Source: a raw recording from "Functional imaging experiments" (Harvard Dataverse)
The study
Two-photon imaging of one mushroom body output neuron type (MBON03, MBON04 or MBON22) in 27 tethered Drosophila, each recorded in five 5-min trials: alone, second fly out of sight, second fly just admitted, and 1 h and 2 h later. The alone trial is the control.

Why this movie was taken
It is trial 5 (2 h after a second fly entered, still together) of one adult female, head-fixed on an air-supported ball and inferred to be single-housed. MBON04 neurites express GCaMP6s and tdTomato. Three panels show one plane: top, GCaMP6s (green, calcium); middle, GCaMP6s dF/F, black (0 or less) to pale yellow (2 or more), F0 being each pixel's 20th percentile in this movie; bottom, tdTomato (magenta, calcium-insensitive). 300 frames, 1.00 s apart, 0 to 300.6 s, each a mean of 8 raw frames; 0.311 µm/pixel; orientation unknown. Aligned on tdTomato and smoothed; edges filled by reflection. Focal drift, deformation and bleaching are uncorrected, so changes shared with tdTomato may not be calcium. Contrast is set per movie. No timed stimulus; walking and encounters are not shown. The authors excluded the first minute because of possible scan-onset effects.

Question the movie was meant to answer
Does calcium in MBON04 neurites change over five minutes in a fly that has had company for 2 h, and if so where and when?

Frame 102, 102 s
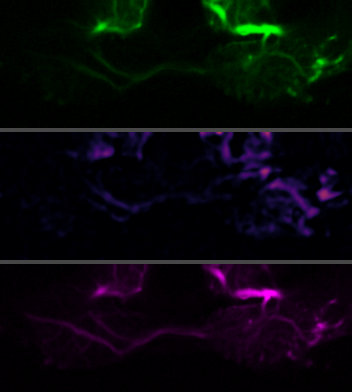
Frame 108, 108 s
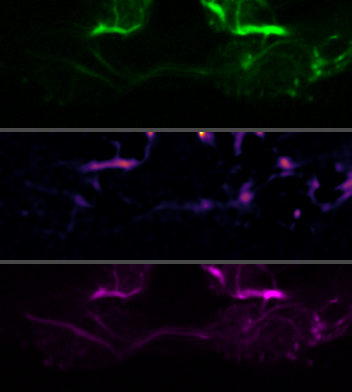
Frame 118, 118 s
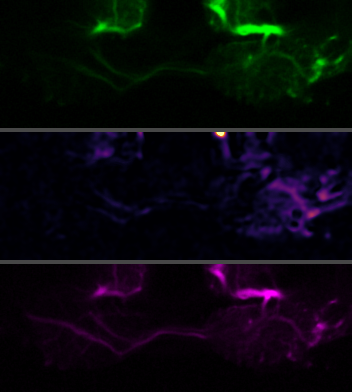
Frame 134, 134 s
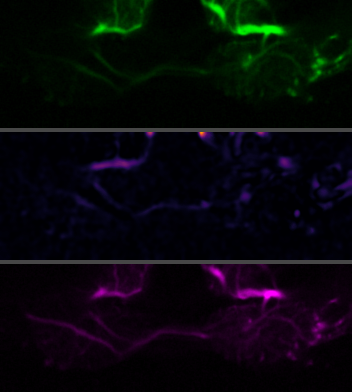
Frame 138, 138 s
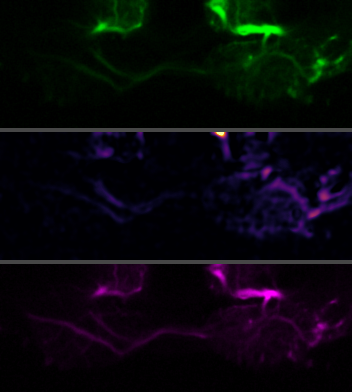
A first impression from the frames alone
Calcium bouts are repeatedly followed 5 to 8 s later by a quiet arbor and a displaced brain. Seen: bouts or elevations near 102, 138, 181, 226 and 260 s are followed by the displaced pattern with a dark arbor at 108, 146, 188, 231 and 265 s. Weaker pairs are 71 then about 78 s, 129 then 134 s, 159 then 167 s, and 237 then 244 s. The notes treat displacement only as a nuisance added to calcium. Inference: the order may be a repeating cycle in which MBON04 activity accompanies or precedes a motor act or posture change that moves the brain, and the neuron is then quiet. Alternatives are that displacement takes active arbor out of the plane, making the quiet optical, or that the pairing is chance because displacement is common. The 120 s bout is followed by quiet at 125 to 126 s without clear displacement, so the rule is not strict.

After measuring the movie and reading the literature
Calcium bouts fall between small brain shifts
In one fly's recording, 10 of 14 calcium bouts in a memory-output neuron were followed within 4 to 9 seconds by a small brain shift, but 9 of 14 were also preceded by one, so the bouts sit between shifts and it is not shown that calcium comes first.

The claim needs four tests: a displacement measure free of calcium, a lag beyond shuffled data, calcium before rather than merely beside displacement, and behaviour. The third came out against it in this movie. The fourth could not be run.

MBON04 in this fly fires in slow bouts, and the brain shifts along one axis that I measured from tdTomato alone. The first reader's pairs are there: in 9 of 9 the arbor ratio falls and displacement rises, though one bout and two shifts are slight. Over all bouts, 10 of 14 are followed by a shift within 4-9 s (p=0.009 or 0.029 by version), but 9 of 14 are preceded by one, and after does not exceed before (p=0.24). Bouts therefore fall between shifts; picking pairs forward in time makes this look like a sequence. The lag correlation is weak (0.20) and does not survive choosing the best lag.

The quiet arbor needs no special cause: calcium falls by much the same amount with or without a later shift, as an ending bout with indicator decay would (inference). It is not mainly optical, since arbor tdTomato rises slightly with displacement and similar shifts barely change the ratio in silent stretches of other trials.

The 1 h trial agrees in part: lag correlation 0.22 and a significant calcium-first asymmetry (p=0.028), but event counts near chance (9 of 14). The three earlier trials show no such lag, with limited power to detect it. Instead, calcium and displacement rise together, significantly in 2 of 3. This change of sign between early and late trials is seen in 5 of 5 recordings but in one fly, with one late and one early trial not significant alone, and with time, drift and company confounded.

Seen: bouts avoiding the displaced position in the late trials, and the opposite earlier. Untested: any motor act, any effect of company, any causal direction, any other fly. A shared slow motor or visceral rhythm is my preferred account. Movement-linked activity is known in flies; only the timing of this neuron against brain shifts was not found in print, and the source paper was not found. The archived treadmill traces, set against a tdTomato index in all 27 flies with iso-alone flies as the time control, would decide it.

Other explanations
1. Chance or half-cycle lobe of two slow signals: about 30%. For: bouts recur about every 17-20 s, so a lag-0 anticorrelation makes lobes near 7-9 s on both sides, as in this movie; best-lag p=0.29 (2 h), 0.067 (1 h). Against: 1 h repeats the lag (p=0.014) and lag-0 sign.

2. Optical: displacement or deformation changes the arbor ratio. About 10% as main cause, but part of the lag-0 dip may be optical. In silent stretches the gain is -0.021 (alone) and +0.014 (before) per index unit versus slopes of -0.049 and -0.063 in 2 h and 1 h; correcting with the worse gain leaves lag 0-2 s at -0.13 (2 h) and -0.28 (1 h). Gain was measured in other trials, not in this one. Arbor tdTomato rises with displacement.

3. MBON04 precedes or drives a posture change: about 7%. Needs calcium-first asymmetry: failed in this movie (p=0.24), passed in 1 h (p=0.028), a check. Needs behaviour or manipulation: not available.

4. Early-late difference from company, versus time, drift, focal plane or fly state: inseparable in one fly.

5. Processing. Rigid alignment on tdTomato removes translation, so the index is what remains (tilt, depth, deformation); 1 s averaging cannot make a 7 s lag; high-pass windows of 8, 12 and 40 s give the same lag value (0.20-0.22). The dF/F panel's dark arbor with hot spots does exaggerate the contrast, because its fixed F0 does not follow displacement.

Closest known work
Nearest opened: PMC10168698 (passages): adult whole-brain activity rises with spontaneous walking. Same: spontaneous activity linked to movement. Differs: measured behaviour, no brain displacement; MBON-β'2mp timing not seen in the passages read. Left as new: only the timing of MBON04 bouts relative to brain shifts, in one fly.
PMC12214772 (passages): larval VNC; brain motion distorts fluorescence, is corrected by green/red ratio, and serves as a stride clock. Differs: larva, peristalsis.
PMC6986700 (opened, no match to the MBON04 terms searched): activating specific MBONs inhibits proboscis extension.
Not opened: PMC9518861 (two-channel motion artefact correction, title and abstract); PMC4393157 (dopaminergic descending neurons and leg movement).

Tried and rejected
- Calcium-first order in this movie: failed (10 of 14 after, 9 of 14 before; asymmetry p=0.24).
- Displacement-specific quiet: no clear difference (2 h -0.66 with, -0.41 without; 1 h -0.58 with, -0.73 without).
- Best-lag test: not significant in 2 h (p=0.29) or 1 h (p=0.067). An earlier index gave 1 h p below 1/188 but 2 h p=0.35.
- Own-PC1 index with one-neurite sign: unreliable with focal steps; replaced by the common template, steps excluded.
- Power: an injected 7 s coupling of weight 0.25 is detected in 20%, 60% and 45% of surrogates (during, before, alone), weight 0.5 in 55%, 90%, 100%; one injection at 0.35 in alone gave p=0.083. So absence of the lag in earlier trials, especially during, is weak evidence.
- Behaviour movie: not in the list.

